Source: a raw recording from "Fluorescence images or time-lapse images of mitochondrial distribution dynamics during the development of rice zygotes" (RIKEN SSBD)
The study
The authors image mitochondria in isolated living rice (Oryza sativa japonica) egg cells and zygotes by confocal microscopy. Egg cells were filmed with or without the actin polymerisation inhibitor latrunculin B.

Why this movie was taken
It is the latrunculin B-treated member of a pair; the other movie shows an untreated control egg cell. Dose and duration are unknown, and the drug was probably added before filming. File names and the paper's abstract say egg cell; the archive title says zygotes. Two greyscale panels show the same field. Left: fluorescence of PC3, a DNA dye used here to stain mitochondrial nucleoids. Right: transmitted light. Probably a single focal plane, so objects may enter or leave focus. 30 frames, 2 s apart, 0 to 58 s (no printed clock). 0.105 µm per pixel; each panel is 54 µm wide. No stimulus is recorded during the movie. Frames were lightly smoothed, with fixed contrast and the same fluorescence scale as the control. There is no registration or bleaching correction, so overall dimming on the left is probably bleaching. It is one cell and was not chosen for what it shows.

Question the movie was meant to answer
How do the PC3-stained mitochondrial nucleoids behave over about a minute in an egg cell treated with an actin inhibitor, compared with an untreated one?

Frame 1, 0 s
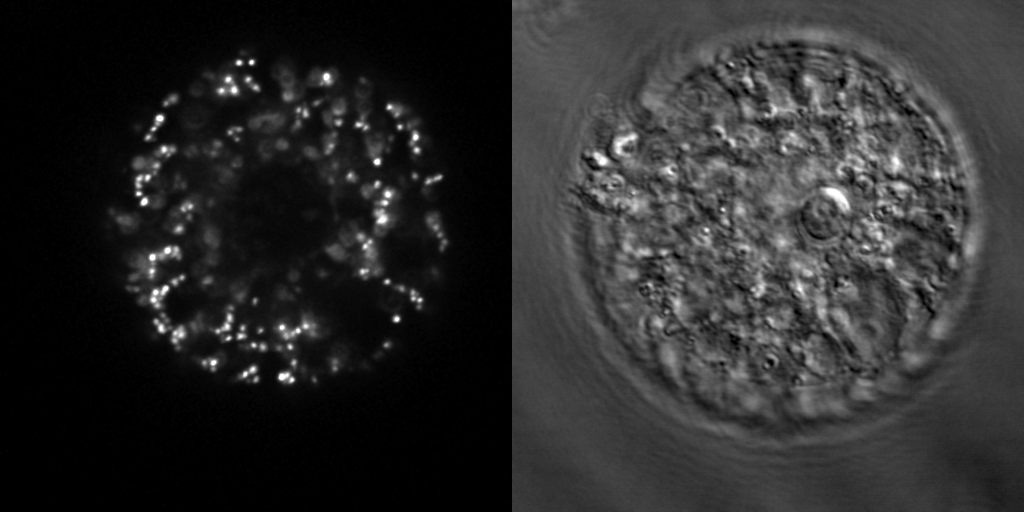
This is an isolated rice egg cell, a wall-poor sphere about 40 µm across that holds much of the mitochondrial stock a zygote would inherit. PC3 binds the DNA in mitochondrial nucleoids, so each bright point reports one nucleoid or a tight group, while mitochondrial membranes and outlines stay unseen. In plant cells generally, myosin motors carry mitochondria along actin filaments, and actin also helps hold the cytoplasmic strands between vacuoles in place. Latrunculin B sequesters actin monomers, so existing filaments shrink as they turn over. The movie asks what nucleoid movement and arrangement remain without that support.

At this moment the nucleoids are spread through the cytoplasm well away from the nucleus, in clusters and short rows. Some rows curve around dark spaces that are probably vacuoles; the clearest matches a smooth compartment in transmitted light. The dark central zone is probably the nucleus, since the large round body, plausibly its nucleolus, lies inside it and coincides with a faint PC3 spot. The dimmer, larger bodies may be plastids or out-of-focus organelles.

Only about a tenth of the nucleoid signal lies within 4 µm of the nuclear margin. In the untreated egg cell about half does, as a dense perinuclear cloud with strands reaching the cortex. The dispersed layout may therefore be an effect of losing actin, but one cell of each kind and one plane cannot prove it.

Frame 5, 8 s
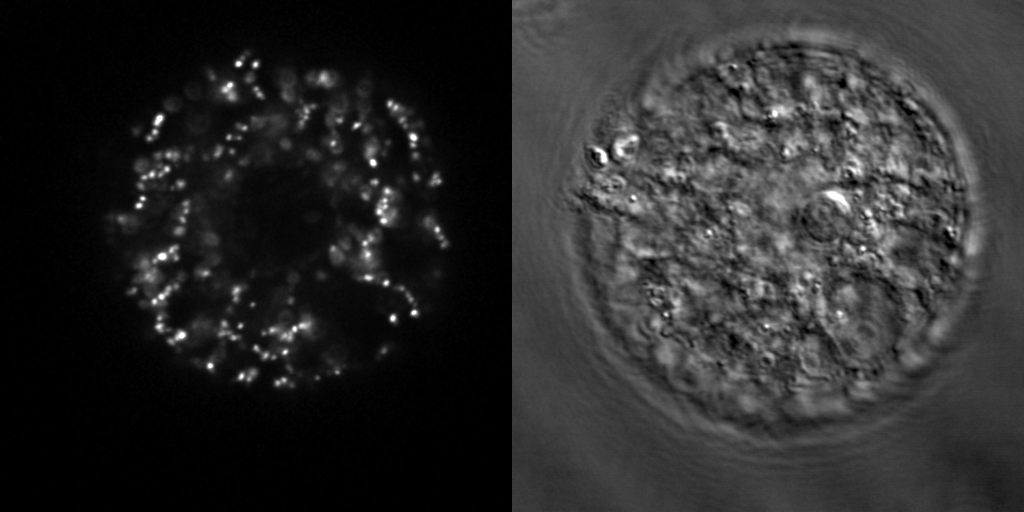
Over these 8 s the egg cell mostly keeps its mitochondrial layout while nucleoids shift within their own neighbourhoods. Along the large vacuole, the lone nucleoid and the inner part of the row barely move, whereas the row's outer end slides about a micrometre along the margin, mostly by 4 s. Thin cytoplasm squeezed beside the vacuole probably confines these mitochondria to its surface.

In the cytoplasm opposite the nucleolus-like body, beneath the nuclear zone, nucleoids regroup more freely, and a loose scatter becomes a tighter arc. Nucleoids on the other side of the nucleus sharpen into short rows, but movement through the focal plane could explain that.

I see no sustained long-range run, though 2 s sampling could miss brief ones. Granules also rearrange in transmitted light, so the cytoplasm is still mobile. It is nevertheless steadier than the untreated egg cell, whose nucleoid pattern is almost completely reshuffled over the same 8 s (correlation about 0.1, against 0.4 here). That fits loss of actin-based transport with wiggling left over. In Arabidopsis mesophyll cells, directional mitochondrial movement needs actin filaments but wiggling does not [PMC7935954]. Residual actin, microtubules or slow cytoplasmic flow could still contribute.

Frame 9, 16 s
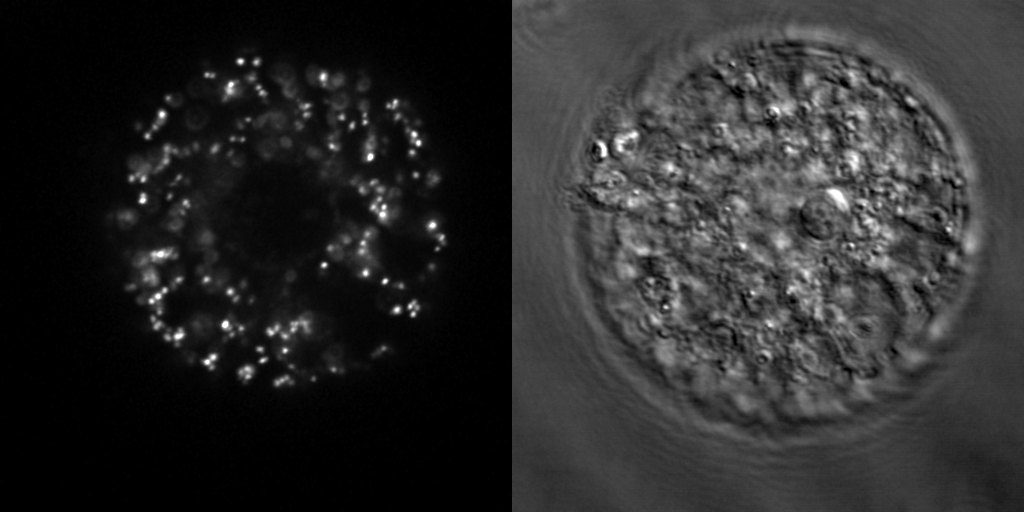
The egg cell keeps its peripheral mitochondrial layout while neighbourhoods go on rearranging. Beside the large vacuole, the lone nucleoid, nearly still before, creeps almost a micrometre toward the row's outer end, mostly by 14 s. A gap opens in the row, leaving a tight outer group apart from its inner members. At roughly 0.1 µm/s this is far slower than fast myosin-driven runs in other plant cells. The vacuole margin may be deforming and carrying mitochondria with it, though jostling or residual transport remain possible.

Elsewhere the groupings look reversible. The arc beneath the nuclear zone loosens again into separate points by 16 s, so its tightening was not lasting aggregation. On the far side of the nucleus, a short row links two clusters around 10–12 s, then becomes uneven. One nucleoid brightens almost in place at the nuclear margin by 16 s, probably entering focus. I still see no sustained long-range run, but that alone does not establish the drug's effect.

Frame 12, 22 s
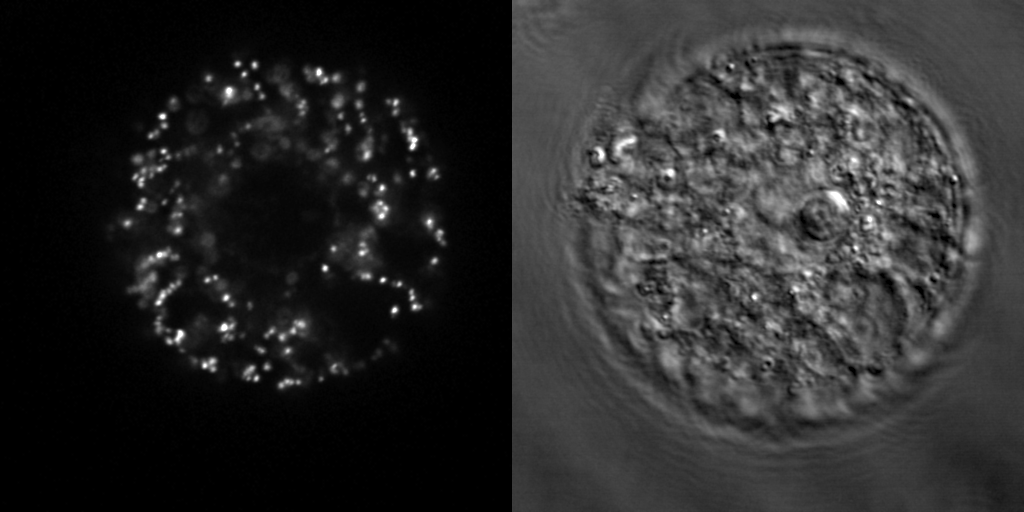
The egg cell closes the gap that had opened beside the large vacuole, so that break was temporary. The outer group does most of this: its tight cluster stretches into a short line by 18 s, and by 20 s two of its nucleoids have moved up to within about 1.3 µm of the inner row, where the gap had been about 2 µm. The resulting chain, still present at 22 s, again links inner cytoplasm to the outer group. The lone nucleoid shifts by only about half a micrometre. Since the gap itself held no clear nucleoid at 16 s, the chain probably reflects mitochondria spreading along a thin strand between two dark compartments, more than long-distance delivery; a nucleoid entering focus could have helped.

A granule that appears to lie inside the vacuole, where a blurred ring has been visible earlier, sharpens at 20 s and is a faint ring again by 22 s. It is probably moving through focus, and such motion would not need actin.

Nucleoids also trace a clearer arc around another dark space, on the opposite side of the cell. The nucleolus-like body holds its position, and I still see no sustained run, which fits confined jostling and shifting vacuole margins.

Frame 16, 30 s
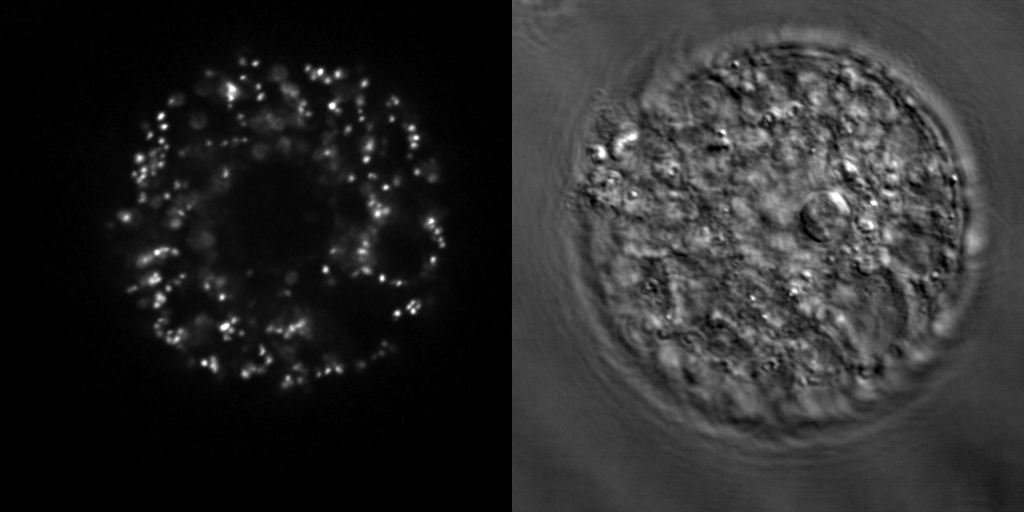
The egg cell again lets a nucleoid chain form and dissolve while its overall layout holds. Beside the large vacuole, the chain separates from the outer group by 26 s, so the link seen at 22 s was as temporary as the earlier gap. By 30 s the outer group has gathered into a tight cluster just over a micrometre from the lone nucleoid, which has shifted only about half a micrometre. The inner chain stays in place and, with nucleoids along the cell edge, outlines the neighbouring dark compartment more fully. This fits mitochondria confined to thin cytoplasm between two vacuoles whose margins flex, though focus changes could also close and break such lines.

On the opposite side, the arc persists around the other dark space. Its nucleoids become less evenly spaced, but they keep lining the outer edge and the dark interior does not fill in. That compartment therefore bounds its mitochondria through the whole interval. The nucleolus-like body stays put while granules around it rearrange. With no sustained run visible, local, reversible shuffling within a stable frame of vacuoles remains the best description; brief motor-driven steps are not excluded.

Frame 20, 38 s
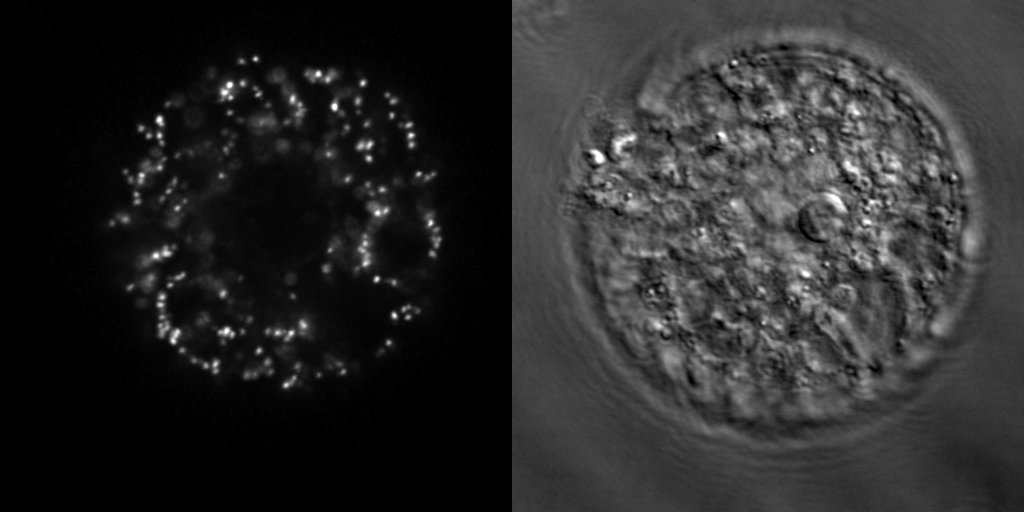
The egg cell keeps nucleoids along the outer edge of the dark compartment opposite the large vacuole, and by 38 s they are spaced into a clear chain. Along its inner margin the signal fades by about 34 s and only partly returns by 38 s, probably as mitochondria leave and re-enter focus. At 38 s the chain also continues along the cell edge beneath a second dark space, where there was a gap at 34 s. Reversible lining-up along probable vacuole margins thus goes on while the compartments themselves stay put.

Next to the large vacuole, nucleoids on the inner side of the neighbouring compartment line up into a short row by 36 s, while the tight outer group spreads slightly again. Such rows show that mitochondria can still align along probable vacuole margins, but not whether residual actin guides them or thin cytoplasm simply confines them.

In transmitted light, a rounded body roughly 2.5 µm across becomes distinct at the vacuole's inner margin between 34 and 38 s, possibly a vesicle or plastid entering focus. The nucleolus-like body stays nearly fixed, and I still see no sustained nucleoid run.

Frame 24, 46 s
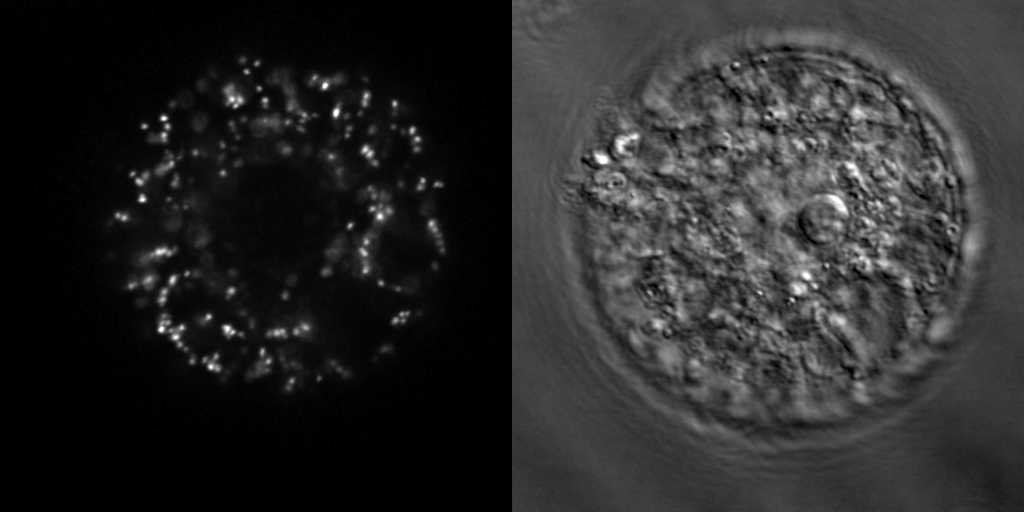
The egg cell holds its vacuole-centred layout, and some nucleoid rows now outlast their neighbours. On the side opposite the large vacuole, nucleoids around the arc extend over the compartment's upper margin by 42 s and still trace much of it at 46 s. A row in the peripheral cytoplasm on the same side of the cell, by contrast, is continuous at 40–44 s and starts to break apart by 46 s. Vacuole surfaces may therefore be steadier confining boundaries, though focus also affects which rows look continuous.

Beside the large vacuole, the inner row and the short strand leading from it persist. The outer group draws in on the lone nucleoid from 40 s, until its nearest members lie less than a micrometre away and the two form one cluster at 46 s. The lone nucleoid itself hardly moves and only dims, probably by slipping partly out of focus. So a neighbourhood can tighten by sub-micrometre shifts without any long-range delivery.

Near the nuclear margin, one nucleoid appears abruptly at 42 s, then barely moves through 46 s. Entry into focus is likelier than transport, but a fast step between frames cannot be excluded. No sustained run is visible.

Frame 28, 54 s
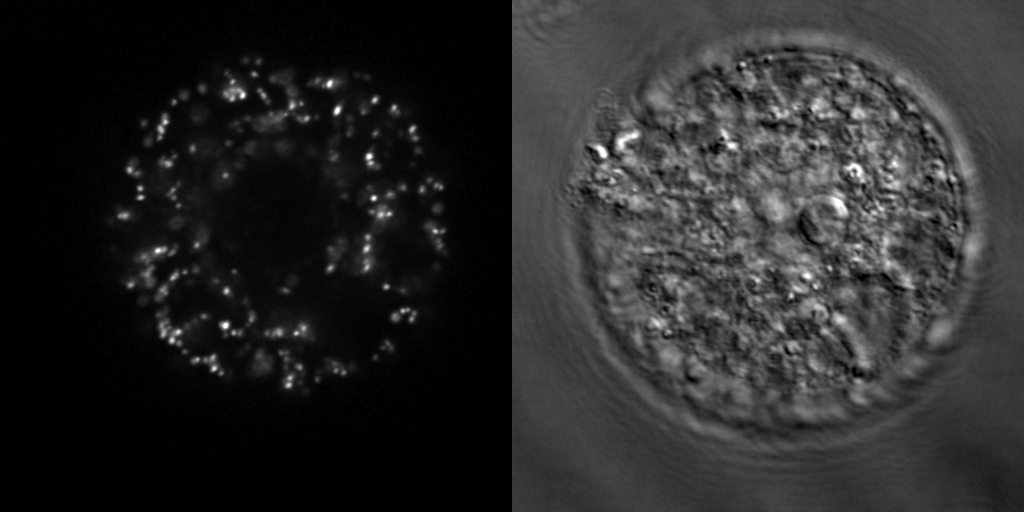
The egg cell keeps its nucleoids along the same probable vacuole margins while the rows they form keep changing. On the side opposite the large vacuole, the arc extends farther round the dark compartment's inner margin, so that by 54 s spaced nucleoids outline most of its perimeter. This strengthens the case for a lasting compartment bounded by mitochondria-bearing cytoplasm, though some of the new points may simply have come into focus.

Beside the large vacuole, the inner row straightens by 52 s and holds. In the strand leading from it, the second nucleoid is dim but stays in place, more likely a focus change than a loss. The outer group spreads again by 50 s yet stays in its neighbourhood. Across the far side of the neighbouring compartment, a row of nucleoids reaches from the inner cluster toward the cell edge by 52 s and is less regular at 54 s. It could be a strand of cytoplasm between vacuoles coming into focus.

The nucleolus-like body and the large vacuole hold their positions while surrounding granules shift. I still see no sustained run, consistent with confined jostling and flexing margins, though residual motor-driven steps cannot be ruled out.

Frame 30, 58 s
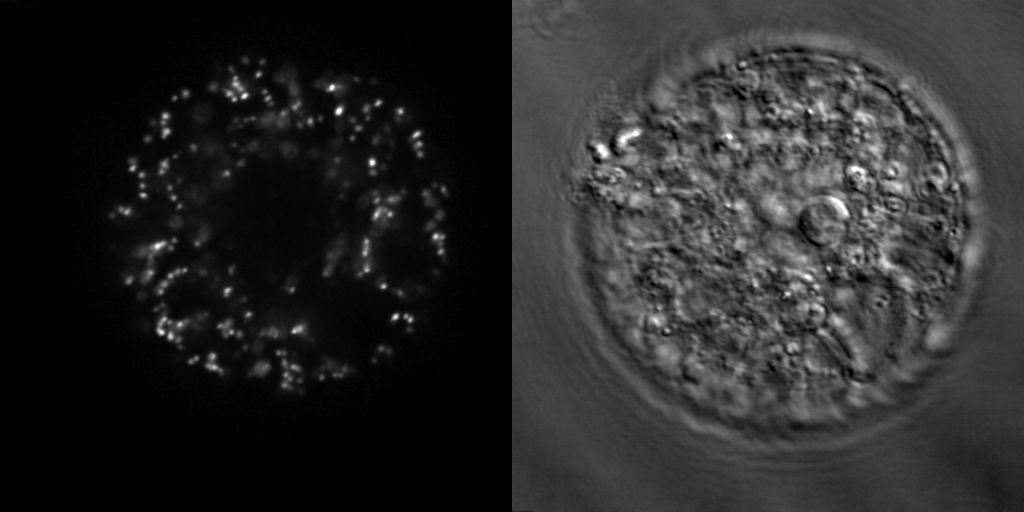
The egg cell ends the minute still shuffling nucleoids locally within a nearly fixed layout. On the side opposite the large vacuole, the near-complete outline seen at 54 s breaks open. By 58 s, nucleoids line up along the compartment's outer and upper margins, while those on its inner side regroup into a loose cluster, though a dark space remains. The row beneath the nuclear zone also loosens, mostly after 56 s.

Beside the large vacuole, the inner row holds and the outer group only rearranges in place. A granule that appears to lie within the vacuole emerges at 56 s and sharpens by 58 s, probably drifting into focus as one did at 20 s.

Across the movie, mitochondrial neighbourhoods persist while rows form and dissolve, with no sustained run visible. The untreated egg cell behaves differently: its nucleoids crowd around the nucleus and along strands to the cortex, and straight displacements of more than 1.2 µm in 8 s are about four to seven times as frequent among those that could be followed. In Arabidopsis root hairs, latrunculin B likewise immobilised most mitochondria, leaving slow residual movement [PMC2694364]. Confined jostling and flexing vacuole margins, with lost actin-based transport, therefore explain this cell best, though residual transport remains possible and each condition is one cell.

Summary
This isolated rice egg cell keeps its mitochondria dispersed through the cytoplasm, around probable vacuoles and well away from a nucleoid-poor zone that is probably the nucleus. Over 58 s in latrunculin B, this broad layout persists while PC3-marked nucleoids regroup locally. Beside the large vacuole, a row slides about a micrometre by 8 s and opens a gap by 16 s. The outer group stretches to close the gap at 18–22 s, separates again by 26 s, and draws in around a nearly still lone nucleoid at 40–46 s. Around a compartment on the opposite side, nucleoids line the outer edge throughout, while the inner margin fades by 34 s, is nearly complete at 54 s and opens by 58 s. The nucleolus-like body holds its position as nearby granules shift. Thin cytoplasm probably confines mitochondria at vacuole surfaces, where jostling and flexing margins move them. Residual actin, microtubules or slow flow could contribute, and some apparent regrouping is probably movement through focus.

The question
The pair of movies gives a clear but unreplicated answer. In the treated cell, nucleoids that could be followed shifted a median of about 0.7 µm in 30 s and rarely more than 1.6 µm, with no sustained long-range run and no lasting, cell-wide aggregation. In the untreated cell the nucleoid pattern turns over much faster: correlation between frames 2 s apart is about 0.36, against 0.63 here, and 0.10 against 0.37 after 8 s. Granules in transmitted light show the same contrast. Straight displacements over 1.2 µm in 8 s are about four to seven times as frequent in the untreated cell. The layouts differ too: about half the untreated nucleoid signal lies within 4 µm of the nucleus, with strands running to the cortex, against about a tenth here. This fits actin driving mitochondrial movement and helping to hold mitochondria near the nucleus and in strands. Slower motion agrees with Arabidopsis root hairs, where latrunculin B stopped most mitochondrial transport [PMC2694364]. With one cell of each kind, no pre-drug view, an unknown dose and one plane, natural variation between cells or focal level is not excluded. Sampling every 2 s could miss brief or vertical runs, and following individuals is least reliable in the crowded, faster control.

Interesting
1. The treated cell lacks the dense perinuclear cloud of nucleoids and the radial strands of the untreated one. Actin may hold mitochondria around the egg nucleus, or these two cells may have differed beforehand. Confidence is high for the difference between the cells and moderate for the drug as its cause. Filming one cell before and after latrunculin B and after washout, with an actin marker and z-stacks, would test this.

2. The probable nuclear zone stays weakly stained in both cells, although PC3 can stain nuclear DNA. The drug is therefore unlikely to be the reason. Low dye may favour nucleoids: with the related dye PC1 in HeLa cells, cytoplasmic nucleoid spots predominated over the nucleus at the lowest concentrations [PMC8113587]. Diffuse egg chromatin could add to this. Confidence is moderate. A PC3 dilution series with a nuclear-envelope marker would tell.

3. Nucleoids repeatedly outline probable vacuoles (30, 38 and 54 s). Vacuole surfaces could shape mitochondrial distribution by confinement or tethering. Confidence is moderate for the association and low for the mechanism. Tonoplast and mitochondrial-membrane markers in fast 3D imaging, with and without actin and microtubule inhibitors, could separate these.

4. Granules sharpen within the large vacuole's outline at 20 s and 56–58 s. They may be vacuolar contents diffusing freely, giving an actin-independent gauge of thermal motion, or organelles above or below the vacuole. Confidence is low. Tonoplast labelling and faster z-stacks would locate them.

